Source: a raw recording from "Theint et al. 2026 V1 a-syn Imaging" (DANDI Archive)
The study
Lewy body dementias involve alpha-synuclein aggregates in cortical neurons and impaired visual perception. Thy1-jRGECO1a mice were injected in primary visual cortex (V1) with alpha-synuclein pre-formed fibrils, which seed aggregates, or a control solution, then imaged awake through a cranial window over the following months.

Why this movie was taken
It is one of many recordings of spontaneous and visually evoked activity; nobody chose it for what it shows. Awake, head-fixed mouse, upper layers of V1, 5 months after injection; fibril or control is not stated. Left: jRGECO1a fluorescence (calcium indicator, brighter when neurons and their processes fire; does not report aggregates). Right: same field, dF/F against each pixel's 30th percentile in the clip, black 0% to white +68%; faint flickering grain is photon noise. By protocol, gratings in one of 8 directions drifted for 1 s each, with 3 s gray between, shown to the opposite eye; onsets and directions are not in the file. Excerpt of 600 of 1500 raw frames (10 Hz), 4 averaged per frame (0.4 s), 0 to 59.6 s. Pixels 1.1 µm. Frames rigidly aligned; motion in depth remains, bleaching uncorrected. Fixed contrast; picture may be rotated or mirrored.

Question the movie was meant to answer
Which cells and processes in this field change in brightness during grating viewing, when, and how often?

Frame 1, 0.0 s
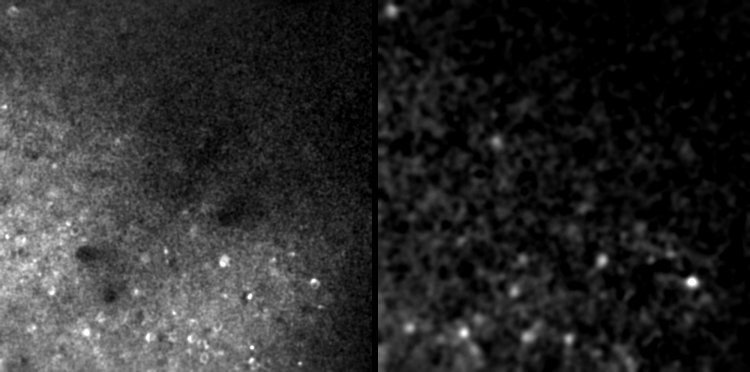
Layer 2/3 pyramidal neurons probably make up most of the labelled cells here, since Thy1 lines label mainly excitatory neurons and the field lies in upper V1. Their somata appear as compact spots and small rings about 10 µm across, set in a haze of neuropil: dendrites and axons too fine to resolve. Spikes open voltage-gated calcium channels, calcium binds jRGECO1a, and fluorescence rises within tens of milliseconds, then decays over several hundred, so each 0.4 s frame blends nearby spikes. In mouse V1 generally, many such neurons prefer one grating orientation or direction, and locomotion and arousal alter their firing. The recording probes which cells respond, how reliably, and how much they fire on their own; it cannot show aggregates.

At this moment activity is sparse. Roughly ten somata stand above their own baseline, most strongly one cell at the edge of the well-lit tissue, and neuropil is only faintly raised. Several bright somata in the raw image show little dF/F, so resting brightness, set by expression as well as calcium, is a poor guide to firing. Dark gaps are probably blood vessels, and the dim region, perhaps shaded by one, could hide active cells. One frame cannot separate evoked from spontaneous firing.

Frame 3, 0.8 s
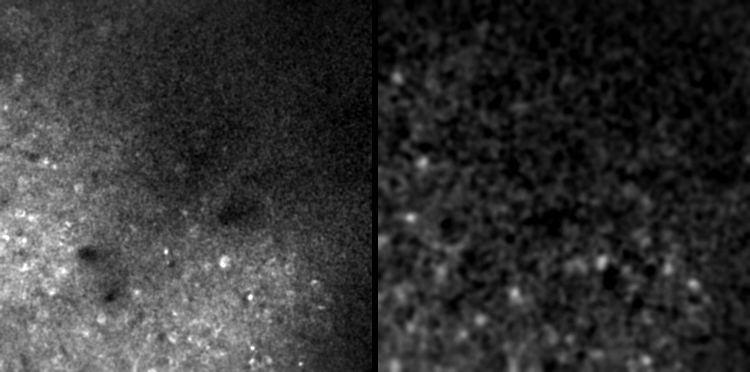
The set of active neurons turns over within 0.8 s, while a broader rise in neuropil signal begins around them. The strongest cell, at the edge of the well-lit tissue, falls to about half its dF/F by 0.4 s and is still moderately raised at 0.8 s. That is close to what a brief burst should leave, since jRGECO1a halves in about 0.4 s once visual drive ends in mouse V1 (PMC4846379), and a little continued spiking would hold the remainder. Several somata along the lower margin also fade, and by 0.8 s a few others rise modestly on the left flank.

Between 0.4 and 0.8 s the whole tissue, including the cell-poor region, brightens by about 7%, which probably reports calcium entering many fine axons and dendrites at once. Movement explains this poorly, because compact bright spots that hardly respond to activity keep the same contrast in all three frames. Two somata in the lower half stay raised throughout. A shared visual drive could produce such a rise, but without the grating onset it cannot be assigned.

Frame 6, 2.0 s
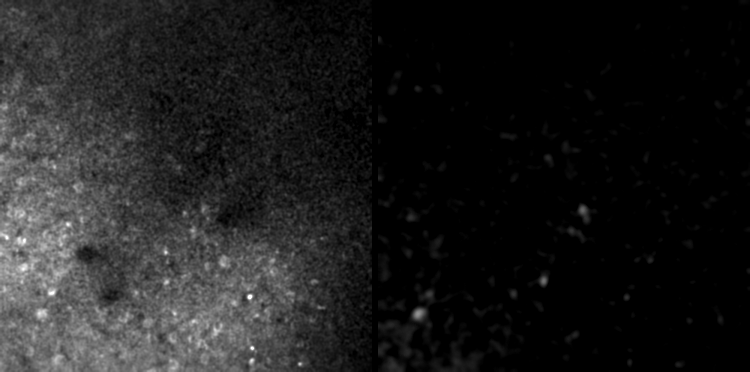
Many neurons on the left flank and lower left brighten together by 1.6 s, with raised neuropil around them, and then calcium falls across the whole field. One left-flank soma climbs over successive frames and a lower-left soma goes from faint to strong, as calcium builds up during repeated spiking; two somata beside the central vessel-like gap also rise. Nearly twenty somata stand out at 1.6 s, about twice as many as at 0.0 s, so this is a shared event and probably reflects common input.

At 2.0 s the mean signal drops by about 14 percentage points in one frame, in cell-rich and cell-poor tissue alike. This probably reports neuropil, and cells above and below the focal plane, clearing calcium after a shared drive ends; the fall is about as fast as jRGECO1a allows. A shift in depth fits badly, since compact bright spots that do not follow activity keep their contrast. The dark dF/F picture means signal below each pixel's own baseline, not silence. The lower-left soma keeps a clear signal through the drop, so it was probably still firing or had not yet cleared its calcium.

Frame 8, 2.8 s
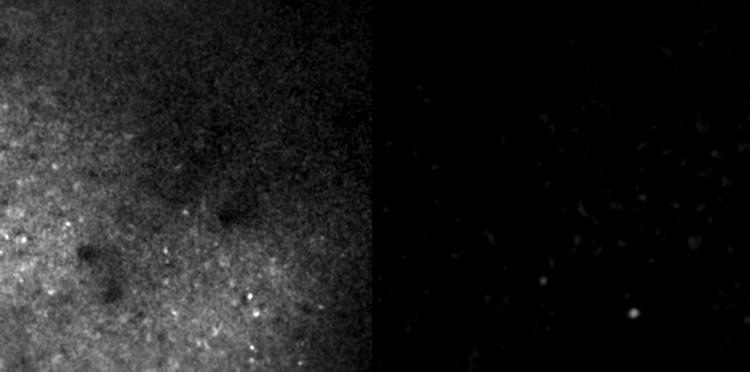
One lower-right neuron probably fires a short burst here while the rest of the field reaches its lowest calcium signal so far. Its soma jumps to strong dF/F at 2.4 s and is clearly weaker but still raised at 2.8 s, the fast rise and slower fall expected as calcium enters during spiking and is then cleared. A compact bright spot just beside it stays in view with no matching rise, so a change of focus does not explain it. A fainter soma nearer the field's centre stays weakly raised throughout.

The lower-left soma loses its dF/F by 2.4 s together with the faint neuropil around it, as if cells and processes that had shared a drive clear their calcium together. The whole field bottoms out at 2.4 s, about 15% below its typical level, and starts back by 2.8 s. The inert spots hold their contrast through this low point, which favours a real fall in calcium over a slipped focal plane. A cell active while its surroundings are low could be firing spontaneously, or could respond to a different part of the visual cycle.

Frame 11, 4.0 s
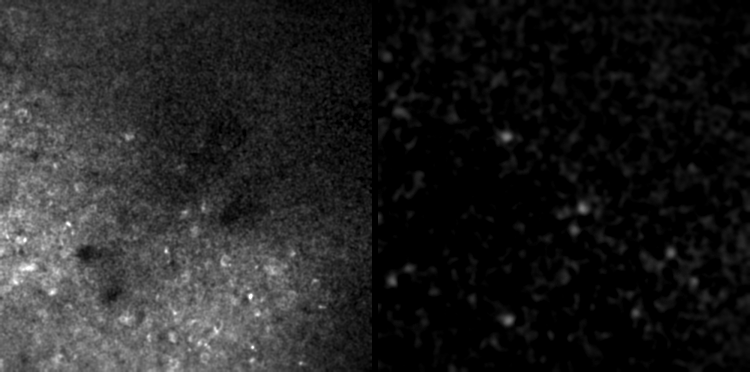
Calcium returns across the whole field at 3.2 s, and several layer 2/3 neurons fire at different times around that recovery. The mean signal climbs about 11 percentage points in one frame, in cell-poor tissue as well, which fits synchronous calcium entry into neuropil; the inert bright spots do not brighten with it, so a returning focal plane is unlikely.

Two adjacent lower-left somata jump together at 3.2 s, weaken by 3.6 s and are nearly gone at 4.0 s, resembling a shared burst followed by calcium clearance. One soma above the central gap rises by 3.6 s and holds, and a lower-centre soma strengthens over three frames, which fits continued spiking. The cells beside the gap are raised in all three of those frames.

The lower-right neuron drops out at 3.2 s, is raised again at 3.6 s, then fades, so it probably fires a second, weaker burst. The field-wide recovery looks like a population event, but the individual somata within it are staggered and no onset is known to tie either to a grating.

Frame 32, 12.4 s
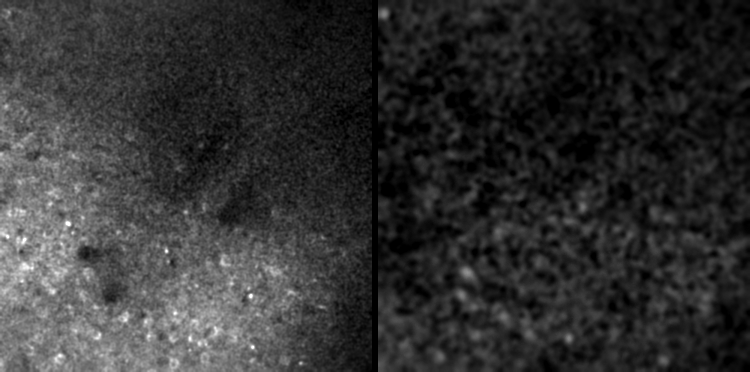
Neuropil rises and falls together across the field with a regular beat, and small groups of layer 2/3 neurons fire within it. Signal is lowest at 6.4 s and again at 10.4 to 10.8 s, spaced like the earlier low point at 2.4 s by about 4 s, the length of one grating-plus-gray cycle. Between them the whole tissue is raised, most at 8.4 to 8.8 s. This timing, with inert bright spots unchanged, suggests visually paced neuropil calcium rather than movement. In mouse V1 generally, neuropil responds to gratings more reliably than single cells do (PMC5519560).

A lower-edge neuron fires twice, peaking at 7.6 and 8.4 s with a dip between, then falls quiet by 8.8 s. The lower-right neuron fires again around 7.2 s. Two lower-centre somata follow: one is strongest at 8.4 s, the other at 8.8 s, and both are still slightly raised at 9.6 s, fitting separate bursts and clearance. After the second low point, two lower-right somata rise at 11.6 to 12.0 s, and a pair beside the lower-left gaps at 12.0 to 12.4 s. The soma by the central gap is raised at 8.8 s and weakly at 12.4 s.

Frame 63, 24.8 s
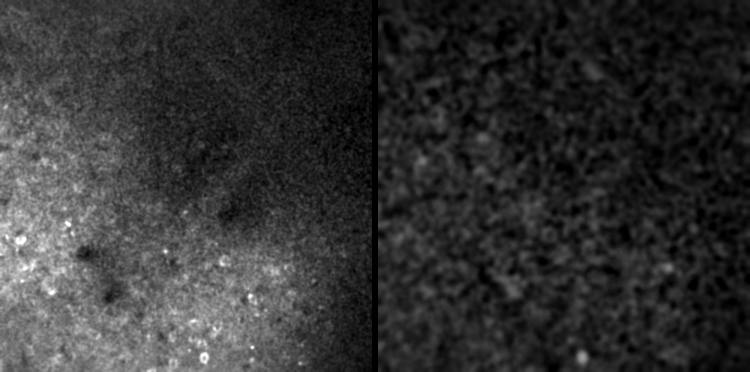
One layer 2/3 neuron at the lower edge fires hard in three successive 4 s cycles, the clearest repeated response so far. Its soma is very strong at 15.2 to 16.4 s, at 19.2 to 20.4 s and at 23.2 to 24.4 s, with a slight dip at 24.0 s, and weaker at the edges of each bout. Its ring, bright around a darker nucleus, stays visible between bouts, so it falls quiet while in focus. Each bout begins as the field recovers from a low point (14.4, 18.0 and 22.0 to 22.4 s), as though cell and neuropil follow the same visual clock. The lower-right neuron starts slightly earlier in the cycle: strong from 14.8 to 16.4 s, then at 18.4 s, and again at 22.4 s while the field is still low.

Other cells fire late in the raised phase. Several left-flank and lower-left somata rise at 16.8 to 17.6 s; a soma by the central gap peaks at 21.2 s, with left-flank and lower-margin somata strong at 21.6 s. Different neurons thus occupy different parts of the cycle. With onsets unknown, these could be responses to grating onset and offset, or to different directions.

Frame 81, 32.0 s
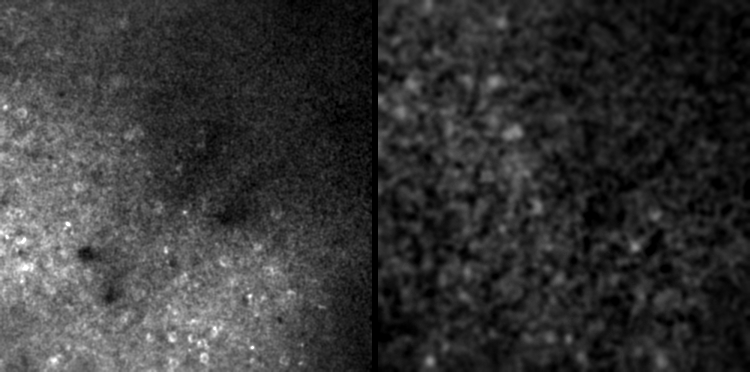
Layer 2/3 neurons fire in succession late in one field-wide cycle, just before calcium falls again across the neuropil. The best case is a lower-half soma below the central gap: slightly raised at 28.8 s, it is very strong at 29.2 and 29.6 s, then largely lost by 30.0 s. A lower-left soma and a left-flank soma are raised with it at 29.2 to 29.6 s, as both were at 17.2 to 17.6 s, and a near neighbour on the left flank peaks later, at 30.0 s, with a trace still visible at 30.4 s. Such repeated partners probably share input or tuning.

The field is lowest at 26.4 and 30.4 s and broadly raised from 27.2 to 29.2 s, keeping the 4 s beat. At the upper edge, a soma in the dim tissue is very strong at 31.2 s and roughly halves at each of the next two frames while the field recovers, the rate expected for jRGECO1a clearance after a burst; the dim region does contain active cells.

The lower-edge neuron is only moderately raised, briefly, at 27.2 s, so it does not answer every cycle equally. By 32.0 s left-flank and upper-left neuropil is strongly raised.

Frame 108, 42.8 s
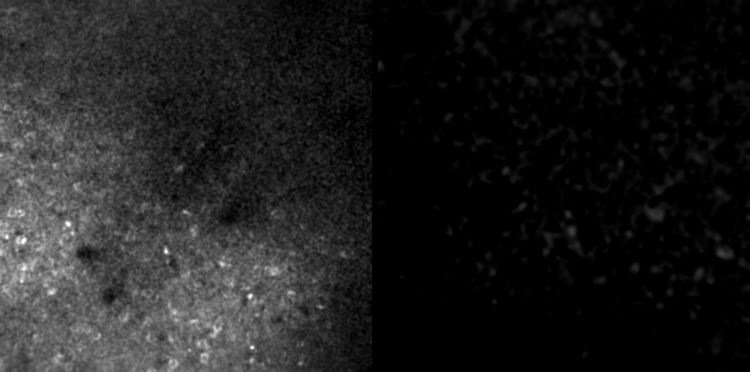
Different layer 2/3 neurons dominate each of the two and a half field-wide cycles here, as expected if successive stimuli drive different cells. At 32.4 s a soma beside the central gap flares for a single frame. Then a soma left of that gap becomes very strong at 33.6 to 34.0 s, joined by a lower-edge soma that peaks at 34.4 s; both are almost gone when the field reaches its low point at 34.8 s. As it recovers, a lower-half soma flashes at 35.2 s, and the lower-edge neuron that fired repeatedly earlier is again very strong from 36.0 to 36.8 s, with two left-flank somata beside each other raised too. It fires once more, weakly, at 39.6 s.

After a low point at 38.4 s, two left-flank somata rise at 39.2 s amid raised neuropil. At 40.8 s another left-flank soma and the soma below the central gap start together; the first stays strong through 41.6 s, while the second declines gradually, fitting sustained spiking and slower decline. The same two cells were raised together at 28.8 to 29.6 s, which favours shared input over chance. The next low point comes at 42.4 s, with the somata still recognisable in the raw image.

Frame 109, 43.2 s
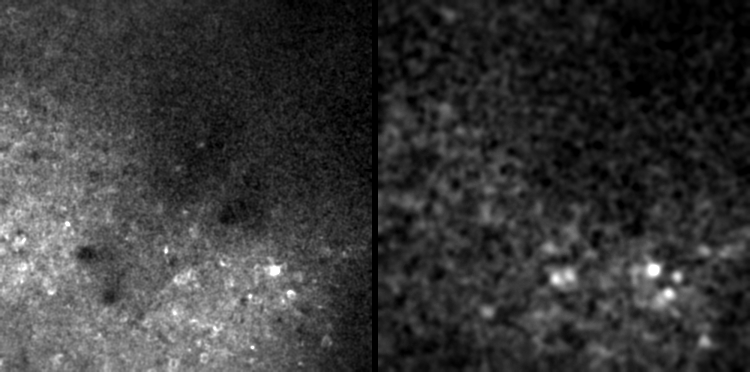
A small group of layer 2/3 neurons in the lower half probably fires within the same 0.4 s, just as neuropil calcium returns across the whole field. The strongest case lies below and to the right of the central gap: a soma faintly in view at 42.8 s becomes the brightest spot in the raw image, with a dF/F rise far above the tissue-wide return. A neighbour just below it, also already visible, brightens too, and a smaller spot joins beside them. Faintly raised neuropil around this cluster could be active processes or out-of-focus cells.

Two touching somata nearer the lower centre also become strong. Their outlines were indistinct before, but resting jRGECO1a is dim and the inert bright spots have not changed, so firing explains them better than refocusing.

The near-synchrony suggests shared input, and its place at the start of a 4 s cycle fits a visual drive, although arousal could also recruit cells together. Most visible somata stay near baseline, so this is a selective subset riding on a population-wide rise in neuropil.

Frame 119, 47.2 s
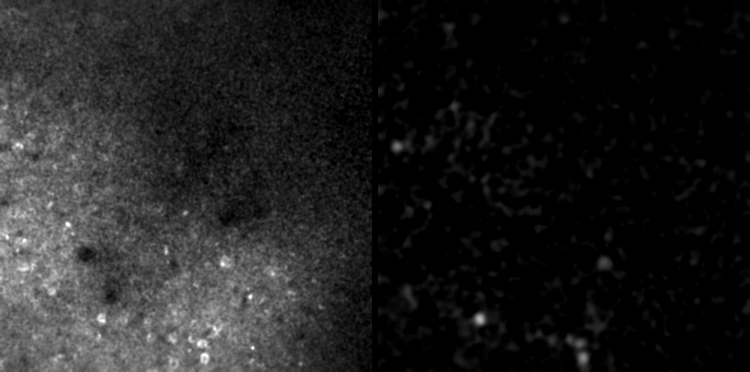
The lower-half neurons that lit up together at 43.2 s fall quiet over about a second, well before the next field-wide low. Their brightest soma stays strong at 43.6 and 44.0 s, then drops close to baseline by 44.4 s, so it probably kept spiking for most of a second before clearing its calcium. The two touching somata fade more evenly, still raised at 44.0 s with only a faint trace at 44.4 s. The surrounding tissue holds steady meanwhile, so these declines belong to the cells and support firing in both groups.

Neuropil signal then sinks from 45.2 s to its low point at 46.4 s, more gradually than in some earlier cycles. One left-flank soma stands out at 46.4 s, is stronger at 46.8 s and is largely gone by 47.2 s: a neuron active while its surroundings are at their lowest.

At 46.8 s a lower-edge soma also flashes briefly, and by 47.2 s a lower-left soma is strong while other lower-edge and left-flank somata rise before the tissue has recovered. A soma below the central gap rises weakly. Somatic firing therefore leads the neuropil's return in this cycle.

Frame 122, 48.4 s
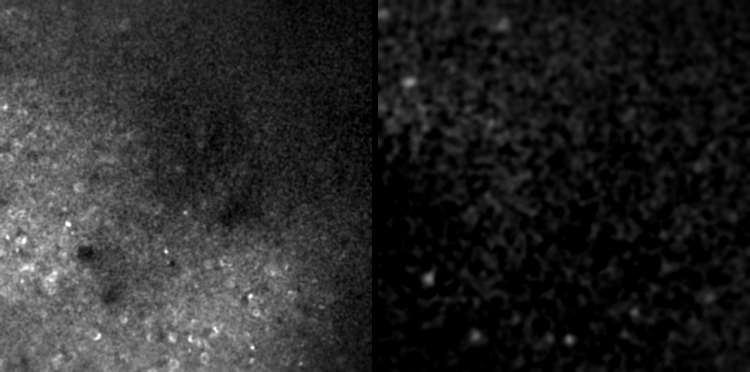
Layer 2/3 neurons fire in short bursts as the tissue recovers, with activity passing from one small set of cells to another. Neuropil returns toward baseline by 47.6 s, and one left-flank soma, already raised, becomes the strongest in view. At 48.0 s it keeps only about a third of that dF/F and is near baseline by 48.4 s. This is a little steeper than jRGECO1a's usual half-decay of about 0.4 s, but still compatible with a burst that ended early in the frame. The lower-left soma holds through 47.6 s and fades by 48.0 s, and a different soma just below it is weakly raised from 47.6 to 48.4 s, probably a neighbour firing in its turn: the inert bright spots and the fine structure around them have not shifted.

The lower-edge neuron that fired repeatedly earlier is moderately raised through 47.6 s, then quiet with its ring still visible.

At 48.4 s an upper-left soma is newly raised amid slightly raised upper neuropil, while much of the lower-left tissue lies below baseline. Neuropil in different patches can therefore rise at different times, as local circuits receive different input.

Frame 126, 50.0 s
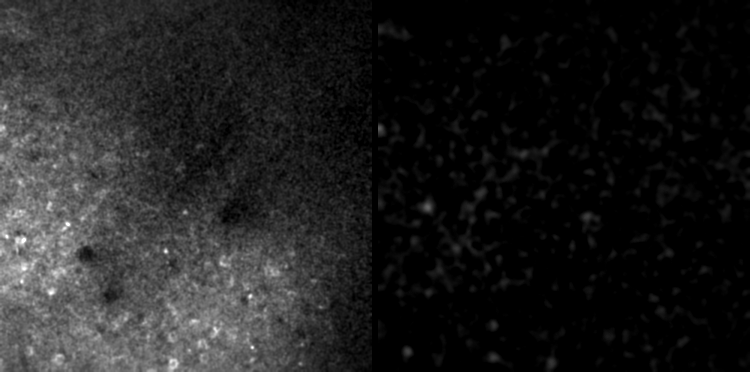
A group of left-flank and lower-left neurons fires in overlapping bursts here, late in a field-wide cycle. One left-flank soma already in view at 48.4 s is raised at 48.8 s, stronger at 49.2 s and still raised at 49.6 s, fitting spiking sustained for about a second. A neighbour just above it rises weakly at 49.2 s, becomes the strongest cell in the field at 49.6 s and stays faintly raised at 50.0 s, so its later onset fits separate firing. Two touching lower-left somata jump together at 48.8 s; one fades by 49.2 s and the other more slowly, as calcium is cleared.

Several of these cells, both left-flank somata and the slower lower-left one, also rose together at 16.8 to 17.6 s. That is about 32 s earlier, the time needed to show eight directions once at 4 s each. Such a repeat suggests that the group prefers a stimulus that has come round again, although the order of directions is not in the file.

The right and lower tissue falls by 49.6 s, before the upper left, so neuropil calcium probably declines at different times in different patches.

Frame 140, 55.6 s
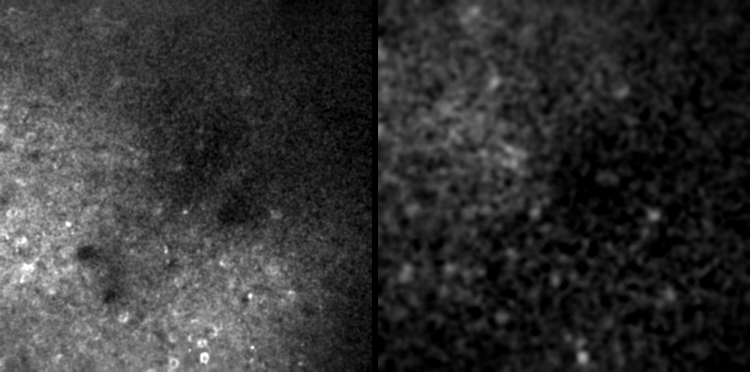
Successive small groups of layer 2/3 neurons fire through this stretch, including two lower-edge neurons, about 35 µm apart, that alternate. After a low point at 50.4 s, several somata rise together at 51.6 s on the left flank and in the lower half as neuropil recovers. The right-hand lower-edge neuron is very strong from 52.0 to 52.8 s, falls quiet, then jumps again at 54.8 s just after the next low point and declines through 55.6 s. These bouts come about 32 s after its bouts near 20 and 24 s, the length of eight 4 s cycles, as if the same stimuli had returned.

The left-hand neuron, near baseline at 50.0 s with its ring in view, is very strong at 54.0 s and still stands out at 54.4 s when nearly all other signal is lowest. By 55.6 s its ring remains near baseline, which fits a burst followed by calcium clearance. A soma below the central gap is strong at 53.2 and 53.6 s, again about 32 s after its activity at 20.8 to 21.6 s, and is lost by 54.0 s.

Upper-left neuropil is raised at 50.8 s and again at 55.6 s while the lower right stays lower, probably shared input to that patch.

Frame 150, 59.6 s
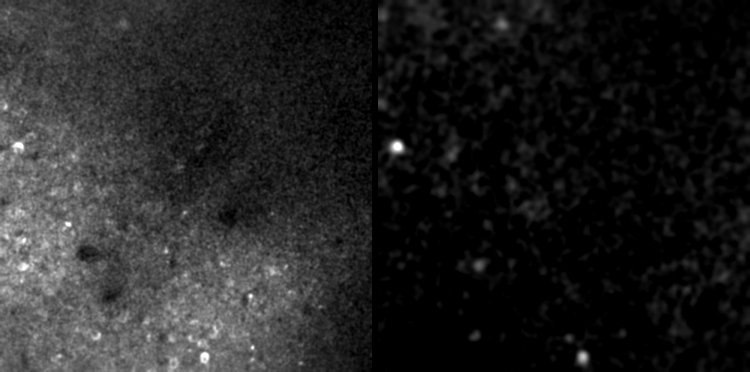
Layer 2/3 neurons still fire in separate bursts, on either side of one more field-wide low. A lower-right soma, slightly raised at 55.6 s, strengthens at 56.0 s, becomes the strongest cell in view at 56.4 s and keeps more than half of that dF/F at 56.8 s before fading as the field falls: a burst followed by calcium clearance at about the rate jRGECO1a allows.

The right-hand lower-edge neuron is near baseline at 56.4 s with its ring visible, so it falls quiet while in focus, and it is strong again at 59.2 to 59.6 s. A left-flank soma becomes very strong over the same two frames. It was the strongest cell in view at 47.6 s, three cycles earlier, so renewed firing explains it better than refocusing.

Neuropil signal is lowest at 57.6 to 58.4 s, keeping the 4 s beat to the end, and by 58.8 s it has returned most strongly in the upper left. The excerpt therefore closes with sparse, selective somatic firing on a population-wide rhythm that matches the grating cycle, though the missing onsets leave open which phase is grating and which is gray.

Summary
Layer 2/3 pyramidal neurons probably supply most of these signals: spikes admit calcium, jRGECO1a brightens, then calcium is cleared. Two kinds of activity appear. Diffuse signal from neuropil and out-of-focus cells rises and falls across the whole field with a period of 3.97 s, with fifteen low points from 2.4 to 58.0 s and a swing of about 15 to 20%. On top of this, small changing groups of somata fire for 0.4 to 2 s.

I had called the low points movement. That now looks wrong: compact bright spots that hardly follow activity do not dim with the tissue, fine structure stays matched in every frame, and residual sideways shift is about half a pixel. Stray screen light is also unlikely, because it would add equally everywhere, whereas the change is proportional to tissue brightness. The rhythm most likely reports visually paced calcium. Grating-evoked neuropil responses are known in mouse V1 and are more reliable than those of single cells (PMC5519560).

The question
The movie answers much of this. A lower-edge neuron is the clearest responder. It is strong in eight of about fifteen cycles (around 8, 15.6, 20, 24, 36.4, 52.4, 55 and 59.4 s) and weaker near 27, 32, 39.6 and 47 s, usually starting as the field recovers. The soma below the central gap is active in five (0 to 1.6, 20.8 to 21.6, 28.8 to 29.6, 40.8 to 41.6 and 53.2 to 53.6 s). One lower-right neuron fires mainly between 2.4 and 22.8 s, most at 14.8 to 16.4 s; another at 11.6 to 12.0, 43.2, 52.0 and 56.4 s. Left-flank and lower-left cells rise together at 16.8 to 17.6 and 48.8 to 49.6 s.

Somatic activity is tied to the phase of the cycle more than chance predicts, with onsets commonest about 1 s and about 2.5 s after each low point. That makes visual drive likely for many cells. Without stimulus onsets, no single burst can be called evoked, and single processes are not resolved.

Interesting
1. The whole field, including cell-poor tissue, follows the 4 s cycle. Three other grating recordings carry a peak near 4 s, though more weakly and one of them irregularly, while a black-screen recording from another mouse varies only about 1% and shows no such rhythm. I am fairly confident this is visually paced calcium, less sure which phase is grating; stimulus-locked arousal could contribute. Stimulus timestamps, running and pupil records, and a calcium-insensitive reference channel would test it.

2. The pattern of active somata resembles itself most after 32 s, eight cycles, and the same delay is the best match in this mouse's 3-month recording. A fixed order of eight directions, with direction-selective cells, would explain this. Confidence is moderate, since only 60 s are shown and the similarity is weak. The stimulus order and more repeats would settle it.

3. The compact spots that persist with little matching dF/F may be indicator accumulated in lysosomes, known for jRGECO1a in mouse V1 (PMC4846379) and in Thy1-jRGECO1a mice (PMC6181368), or lipofuscin. I am confident they are stable, unsure what they are. Spectral imaging and lysosome staining afterward would help.

